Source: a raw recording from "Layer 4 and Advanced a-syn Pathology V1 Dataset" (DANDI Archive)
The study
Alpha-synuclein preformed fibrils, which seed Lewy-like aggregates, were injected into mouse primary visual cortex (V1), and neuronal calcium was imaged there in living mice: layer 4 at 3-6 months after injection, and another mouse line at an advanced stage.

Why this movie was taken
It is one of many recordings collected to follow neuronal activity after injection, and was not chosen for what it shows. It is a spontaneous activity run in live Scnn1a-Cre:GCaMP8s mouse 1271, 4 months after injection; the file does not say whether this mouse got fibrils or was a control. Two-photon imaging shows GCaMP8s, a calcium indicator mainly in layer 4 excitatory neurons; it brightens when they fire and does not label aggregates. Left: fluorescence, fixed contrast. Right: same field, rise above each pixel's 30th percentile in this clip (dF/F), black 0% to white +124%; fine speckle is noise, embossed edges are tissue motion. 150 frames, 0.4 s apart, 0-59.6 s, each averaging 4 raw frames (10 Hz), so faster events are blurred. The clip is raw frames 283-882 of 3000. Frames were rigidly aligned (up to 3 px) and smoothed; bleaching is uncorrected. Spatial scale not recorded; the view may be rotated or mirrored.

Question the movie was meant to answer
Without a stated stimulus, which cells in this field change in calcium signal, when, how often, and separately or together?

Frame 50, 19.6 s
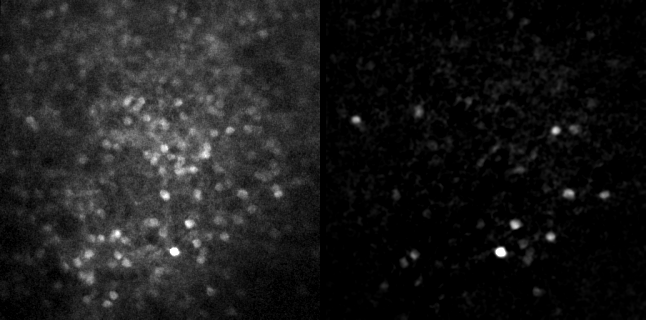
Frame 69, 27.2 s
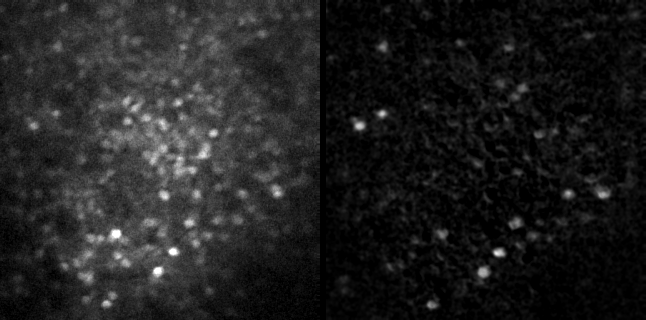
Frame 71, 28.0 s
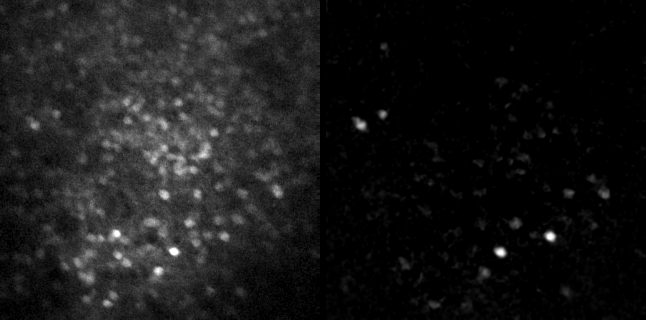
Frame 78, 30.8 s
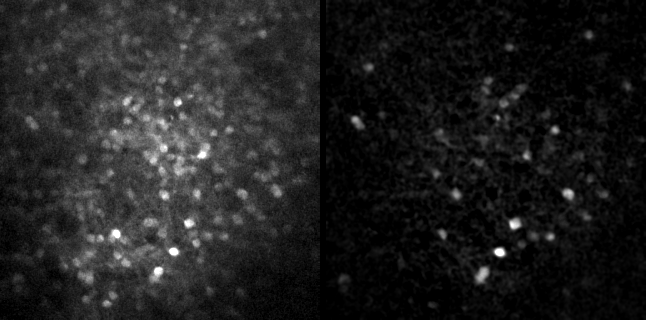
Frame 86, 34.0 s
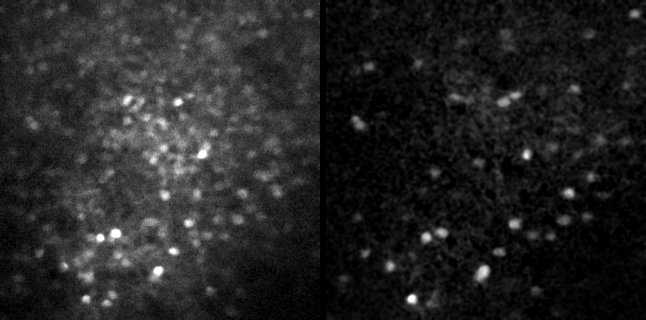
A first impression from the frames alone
Layer 4 exchanges most of its active set twice, and the second exchange is partly a return. Seen: the neurons raised up to 16 s fade almost together by 18.4 s, a different set then dominates until about 42 s, and a third follows. The process-bearing neuron beside the central one is active early, nearly absent in the middle period and active again from about 43.6 s, while the fine tissue texture also moves part of the way back. Earlier notes counted 90 of 131 active sites as active in only one period. Inference: either the network moves between states (arousal, running) with different active ensembles, or the focal plane steps to another depth and partly back. The partial return of texture and cell together favours some focus contribution; unchanged quiet somata and off-scale bursts argue against focus alone.

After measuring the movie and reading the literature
Layer 4 swaps active cells as tissue motion begins
In one awake mouse recording, a group of steadily active visual cortex neurons faded within seconds, just as the brain image began to shake as it might when an animal moves, and other neurons took over one by one; a claimed second swap and partial return is weak.

What cannot be settled comes first: there is no treadmill, eye or depth record, so the cause of this switch is untested.

For the first 16 s a group of neurons in this layer 4 field is tonically bright. Around frame 43 it fades and another group takes over. Of 44 cells active early and 39 active in the middle period, one is shared, against 10.9 expected from shifted traces. The count varies with settings (0 to 19), but overlap is below the null mean in all twelve tried and significantly so in nine. Decorrelation peaks at frame 45 at 0.85, against a familywise null of 0.57. About a fifth of active ROIs fall and a fifth rise substantially, so 'most of the active set' fits the strongly active cells only.

The tissue begins to shake at the same moment: frame-to-frame displacement rises from 0.15 px to 2.2 px, then stays near 1 px for over 20 s. This would fit running or a postural movement, which is inference.

Is it focus? Falling cells fade over about eight frames and rising cells join singly over 16 s, at somata visible beforehand. Fast displacement does not predict cell signals. Against my reading, texture decorrelates, a lasting 1 px offset appears, and even quiet somata vary slightly more across the switch. Texture also follows the active cells, so it cannot separate neuropil light from axial motion. My quiet-soma test is partly circular and insensitive to blur. I keep a minor focus contribution at even odds, and focus as the main cause at about 15%.

The second exchange does not match the first: change at frames 105-113 is at or below the pointwise null, and shut-offs are scattered. The return of the set is not shown: 14 shared cells against 16.1 expected, with a correlation below the null. The process-bearing cell and about a third of the falling cells (10 of 31) do recover.

Abrupt changes pass the familywise null in four of five other movies, one marginally, and mouse 1152 shows a recurring set. The strongest motion rise and set change coincide within three frames in only two of six movies. A gaze shift over a static scene remains open.

Opposed locomotion-related neurons in spontaneous visual cortex recordings are known in L2/3 (PMC8376248), and layer 4 responses to movement are too (PMC5030095, PMC9512619). What is left is one clear example. Treatment is unknown, so nothing here bears on fibrils.

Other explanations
1) Focal-plane shift as main cause: about 15%; as a minor contribution: about 50%. For: motion at the switch, texture and quiet-soma changes, lasting offset. Against: staggered onsets, multi-frame fade, no jitter-locked signals. The texture argument is confounded: over frames 49-150 texture follows falling cells (r 0.81) and rising cells (-0.87), displacement poorly (R2 0.17), as neuropil light would. But within M alone its correlation with the falling cells is 0.08 (rising cells still -0.72), and shared axial motion would also make texture and cells covary, so this does not exclude focus. The process brightens with its soma (r 0.72 in E). Just at frames 42-46 it is 2 units below prediction, and in M about 8 above, where the linear fit is extrapolated; not a clean focus marker either way. Limits: quiet somata were selected for not changing (circular), the measure is insensitive to synthetic blur, and other runs are different fields (r about 0.1), so no positive control.

2) Gaze shift over a lit static scene: about 25%, overlapping the neural account. For: tonic plateaus, replacement, recurrence in 1152 without a motion change. Against: onsets over 16 s. Untestable: no eye trace, lighting unknown.

3) Processing: under 5%. Averaging four raw frames blurs motion and hides fast events but does not make opposite lasting changes in neighbouring somata. Rigid alignment was redone at sub-pixel level and the result stayed. Measurements used the left panel, so dF/F display scaling is irrelevant; saturation is small. The 60 s excerpt does limit the claim: one event, and baseline percentiles taken within the clip change the overlap count.

4) Fibril effect: untestable; treatment unknown.

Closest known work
Nearest: PMC8376248 (opened by passages): spontaneous two-photon imaging in L2/3 of awake mouse visual cortex, with example neurons positively and negatively correlated with measured locomotion (Fig. 1 supplement 4). Same: opposed cells in a spontaneous session. Differs: L2/3, locomotion measured, followed over weeks. Left as new: one example of abrupt replacement of tonic cells in a layer 4 line, without behaviour.
PMC5030095 (opened by passages): L4 excitatory locomotion responses resemble L2/3 and depend on context; in darkness excitatory cells are largely non-responsive, which speaks against a pure locomotion account if it was dark.
PMC9512619 (opened by passages): fidgets in Allen data including Scnn1a; 47% of neurons co-active, four response types across layers. Differs: brief, camera-scored events.
PMC7318612 (opened by passages): z-shifts of several microns occur; somata change relatively little, boutons much.
PMC8643497 (opened by passages): striatal fibrils raise spontaneous and whisking activity in S1 L2/3; treatment known there.
PMC8967903, PMC11281783: seen in search only, not opened.

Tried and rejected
Texture as proof of focus: covaries with active cells, though not decisively. Another run of this mouse as a focus control: different field. Quiet-soma brightness: partly circular, insensitive to mild blur, and slightly raised at the switch. Process-to-soma ratio: noisy. One-period count: close to null. General motion-change link: significant only in 1780. Strict E/M exclusion: depends on threshold. First registration failed on a library argument, replaced in a check.

